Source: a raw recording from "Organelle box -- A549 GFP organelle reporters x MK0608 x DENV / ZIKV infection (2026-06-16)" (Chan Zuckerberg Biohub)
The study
Live A549 human lung adenocarcinoma cells carry one GFP organelle marker and one mCherry virus reporter. Wells combine no infection, or the virus matching the reporter, with the antiviral MK-0608 (blocks viral genome replication) or its solvent DMSO.

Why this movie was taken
It is one of 9 fields of the uninfected, DMSO (vehicle) control; other wells filmed with this marker have dengue virus, MK-0608 at 30 µM, or both. Top left: GFP-TOMM20 (mitochondrial outer membrane), a maximum projection that may not span the cells' whole depth. Top right: label-free phase, one plane. Bottom left: mCherry pAL40, a dengue infection sensor; from general knowledge, such sensors sit in the endoplasmic reticulum and move into the nucleus once cut by the viral protease. Bottom right: merge, GFP green, mCherry magenta. Spinning-disk confocal, 0.353 µm per pixel; four frames, at 0, 6, 12 and 18 h after the first, so cells can move, divide or detach unseen between them. Fluorescence is reduced in size, with gamma 0.7 and fixed contrast; the brightest parts can saturate. No correction for bleaching, drift or focus. Fields may overlap. It was not chosen for what it shows.

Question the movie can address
Without virus or drug, what do the cells, their mitochondria and the sensor signal look like over 18 h, and does anything change?

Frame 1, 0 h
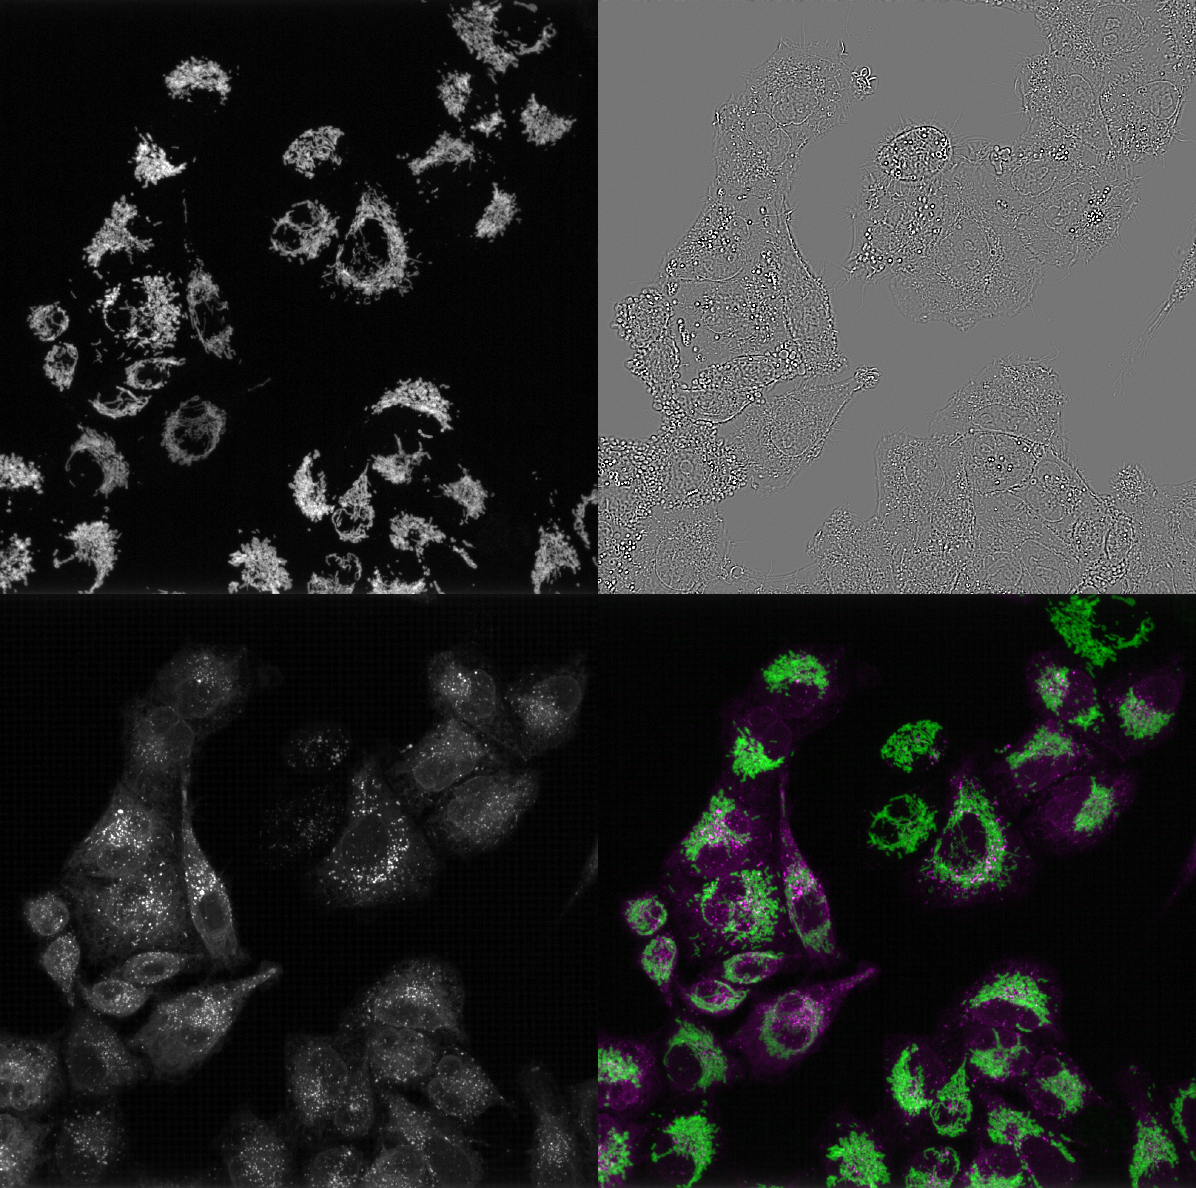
These A549 cells, epithelial-like cells from a lung tumour, use mitochondria that constantly fuse, divide and travel along microtubules. GFP-TOMM20, part of the import receptor on the outer membrane, outlines those mitochondria. The pAL40 sensor should stay tethered to the ER until the dengue protease cuts it and frees mCherry to enter the nucleus. With no virus and only DMSO, this well tests how much shape, mitochondrial layout and sensor location vary on their own.

The cells are mostly spread and attached in loose islands with open space between them. Mitochondria gather around the nucleus, often as a crescent on one side, leaving the thin cell margins nearly empty. Their form differs between neighbours: one large cell in the left island holds many short, separate pieces, while others keep longer tubules, so fragmentation here needs no infection.

The sensor gives a diffuse cytoplasmic signal plus bright puncta, and several nuclei are clearly darker than the cytoplasm, as expected for uncut sensor. The puncta are probably lysosomes holding acid-resistant mCherry, though nothing here marks lysosomes. Expression is uneven: a compact, rounded cell and its neighbour show little beyond dim puncta, and a cell at the upper edge shows almost none, so these would report poorly.

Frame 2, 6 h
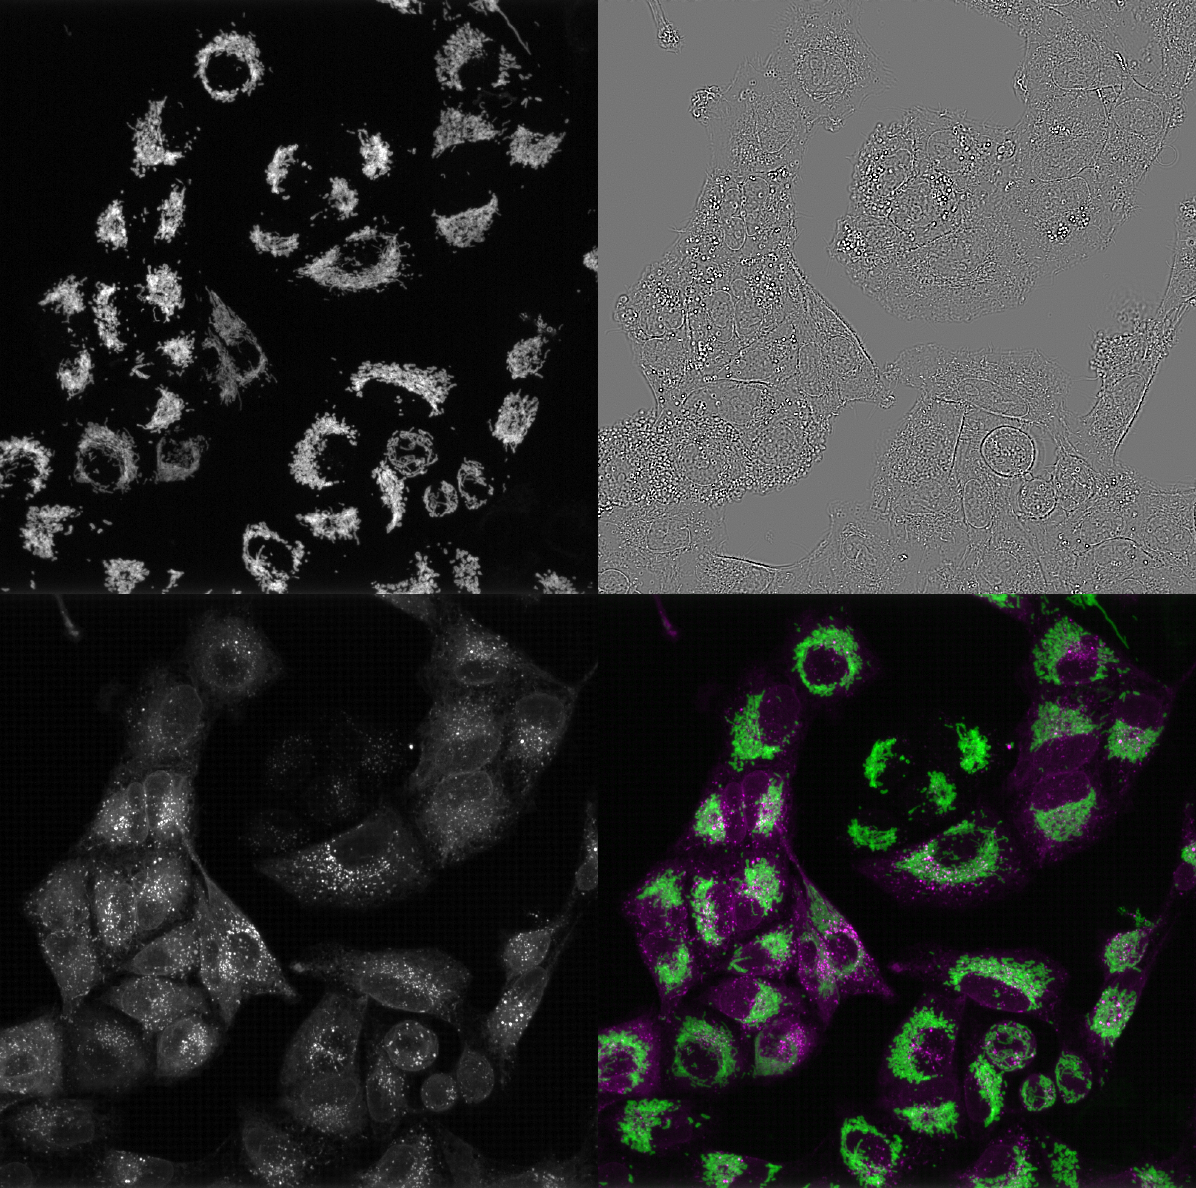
The uninfected cells are proliferating: where the compact, rounded cell and its neighbour sat, four smaller cells now hold separate mitochondrial clusters. All four have dim sensor, so both low expressers probably divided and passed weak expression to their daughters, though the divisions fell between frames. In the left island, two cells with close-set nuclei replace the upper cell, and another pair lies where the large cell with fragmented mitochondria was. That fragmentation may therefore have been partly preparation for division, since HeLa cells fragment their mitochondria in G2, before mitosis (PMC3542011).

In the lower island, one cell has rounded up, probably in mitosis: a central patch excludes the sensor without a clear nuclear rim, as condensed chromosomes would. The mitochondria around its periphery are still thread-like, so entry into division has not visibly cut them into pieces here, which weakens the G2 reading of the fragmented cell. The two small round cells beside it are probably new daughters, also with looping tubules. Elsewhere, small cells in the left island have flattened and their mitochondria have regathered beside the nucleus.

No nucleus clearly outshines its cytoplasm in the sensor channel, so division and cell rounding have not mimicked a positive readout here.

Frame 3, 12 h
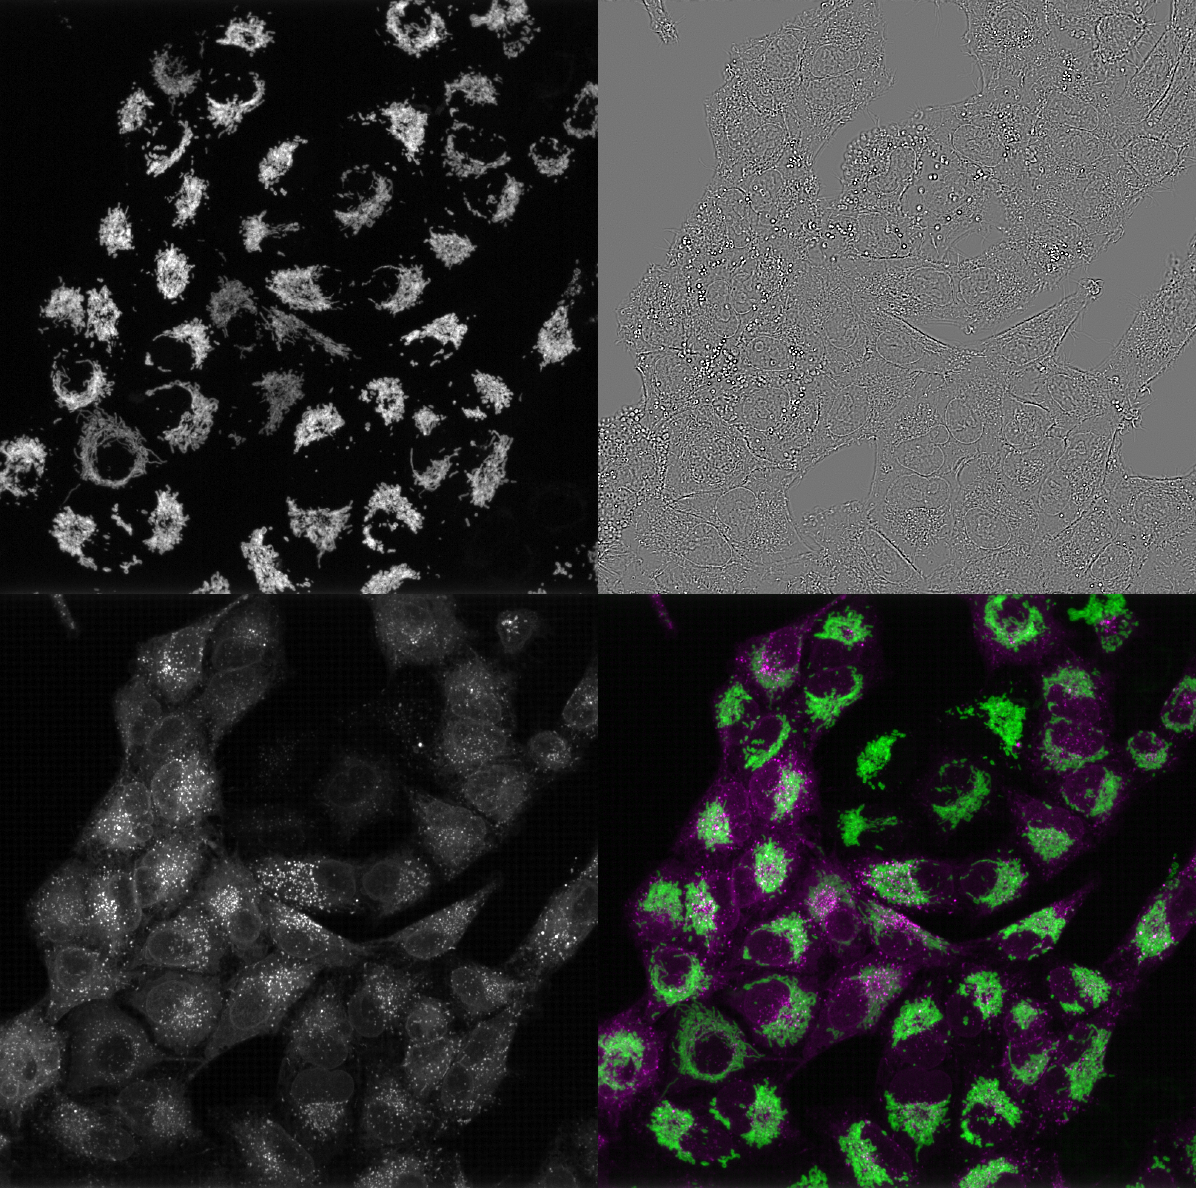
Proliferation and spreading are closing the gaps: the left, central and lower islands now touch, and cells cover about 80% of the field, against about 60% at the start. In the lower island, the rounded cell and its two small neighbours have been replaced by flattened cells with mitochondria gathered beside their nuclei, which supports mitosis and early G1 rather than damage. The large cell just below the low expressers has given way to two cells, probably daughters. One carries about three times as many bright puncta as the other, perhaps because lysosomes were shared unevenly. Three of the low expressers remain very dim. A fourth cell among them has two to three times their sensor signal, a visible nuclear rim and weaker TOMM20, so it is either regaining expression or a newcomer.

At the upper end of the left island, two cells with close-set nuclei replace a cell that held a ring of mitochondria, and a wedge-shaped cell with dim TOMM20 and strong sensor has probably moved in from outside the field.

Mitochondrial form still varies. A large cell in the left island has a ring of long tubules reaching outward, while many neighbours keep short, compact clusters. Some dim-TOMM20 cells also show well-resolved tubules, so marker level should not be read as mitochondrial health.

No nucleus clearly outshines its cytoplasm, so crowding and division still leave the sensor looking uncut.

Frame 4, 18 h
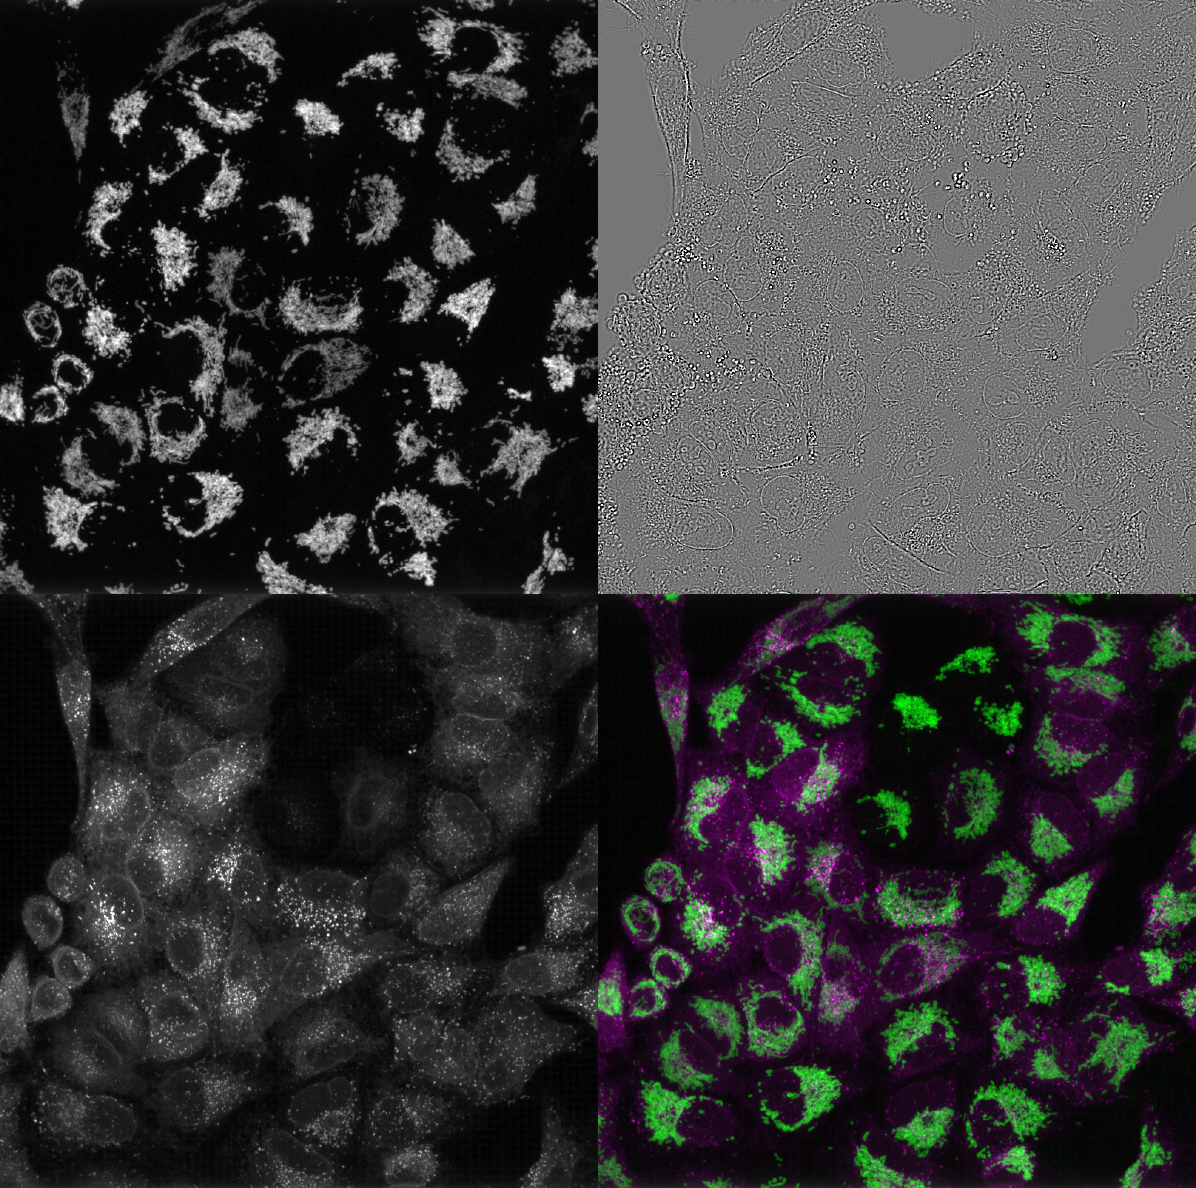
The uninfected cells keep dividing and filling space, and now cover about 90% of the field. At the left edge, four small round cells in two pairs now occupy the area where at least two flattened cells lay, so two neighbours, perhaps sisters, probably divided close together in time. Their mitochondria form thin, looping tubules around the cell centre, which suits daughters that have not yet respread better than dying cells. The ring-shaped, dim-TOMM20 cell has been replaced by two cells with fairly dim TOMM20, probably daughters that inherited its low marker level. The very dim sensor cells now number four rather than three, so one probably divided, although a similar cell could have entered from the upper edge. The brighter cell among them has gained more sensor, reaching at least two and a half times the level of any of the four, so low expression may be reversible if it belongs to their lineage.

Cells also move: an elongated cell with dim TOMM20 now lies at the upper left, where only a thin tip showed before. The other elongated dim cell beside it is probably the wedge-shaped cell already there at 12 h, now stretched along the island's margin.

Most mitochondria remain in perinuclear crescents, with no shared drift toward fragmentation or swelling. No nucleus clearly outshines its cytoplasm, even in the round cells, so the 18 h baseline is growth, movement and sensor that still looks uncut.

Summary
These A549 cells grow, divide and spread while their mitochondria are repeatedly redistributed around the nucleus. At 0 h they form loose islands covering about 60% of the field, with GFP-TOMM20 mostly in perinuclear crescents but organised differently between neighbours, from short pieces to long tubules. By 6 h, four dim-sensor cells replace two, probably by division, and one lower-island cell has rounded up, probably in mitosis but with thread-like mitochondria, beside two small round cells. By 12 h the round cells have been replaced by flattened ones with mitochondria beside their nuclei, as expected if daughters respread. By 18 h cells cover about 90% of the field, two new pairs of small round cells lie at the left edge, and mitochondrial clusters have risen from the low thirties to the low fifties by rough count, including cells that moved in. The pAL40 sensor stays cytoplasmic and punctate throughout, with a steady density of puncta per cell-covered area. Known biology suggests that microtubule transport, fusion and fission drive the mitochondrial rearrangements, but six-hour gaps hide those events.

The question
Without virus or drug, the population changes but shows no infection-like sensor response. Cells crowd, move and probably divide across all four frames, and no death is evident, though detachment between frames could be missed. Mitochondria vary by cell and probably by division stage, most clearly in the rounded cell at 6 h and the paired cells at 18 h, without a shared shift toward fragmentation or swelling. No nucleus clearly outshines its cytoplasm in any frame, whereas a dengue-infected DMSO field of the same experiment shows about forty bright nuclei by 12 h, so the sensor here looks uncut. Uninfected cells carrying a similar ER-anchored reporter also showed no nuclear increase (PMC9640912). This field answers the question clearly for general appearance and sensor location, but only partly for mitochondrial dynamics. It cannot separate an effect of DMSO from normal growth.

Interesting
Neighbouring cells may divide close together. Small round cells lie in adjacent pairs at 18 h, and small cells are grouped similarly in the left island at 0 h. Sisters may keep similar cell-cycle timing; I am moderately confident of recent division but not of kinship. Frames every 10 minutes with lineage tracking would test this.

Weak sensor expression may be inherited, yet perhaps reversible. The very dim cells go from two to four, then three, then four, while one cell among them is brighter at 12 h and brighter again at 18 h, with dimmer TOMM20. It may be regaining expression or may be a newcomer. I am moderately confident for the first divisions and have low confidence in reversal. Lineage tracking, then infection, would show whether dim cells miss infections.

Dim-TOMM20 cells often show long tubules, clearest in the ring-shaped cell at 12 h. High marker levels might cluster mitochondria, or brightness and crowding might hide tubules. Confidence is low; sorting cells by GFP and staining an independent mitochondrial protein would separate these.

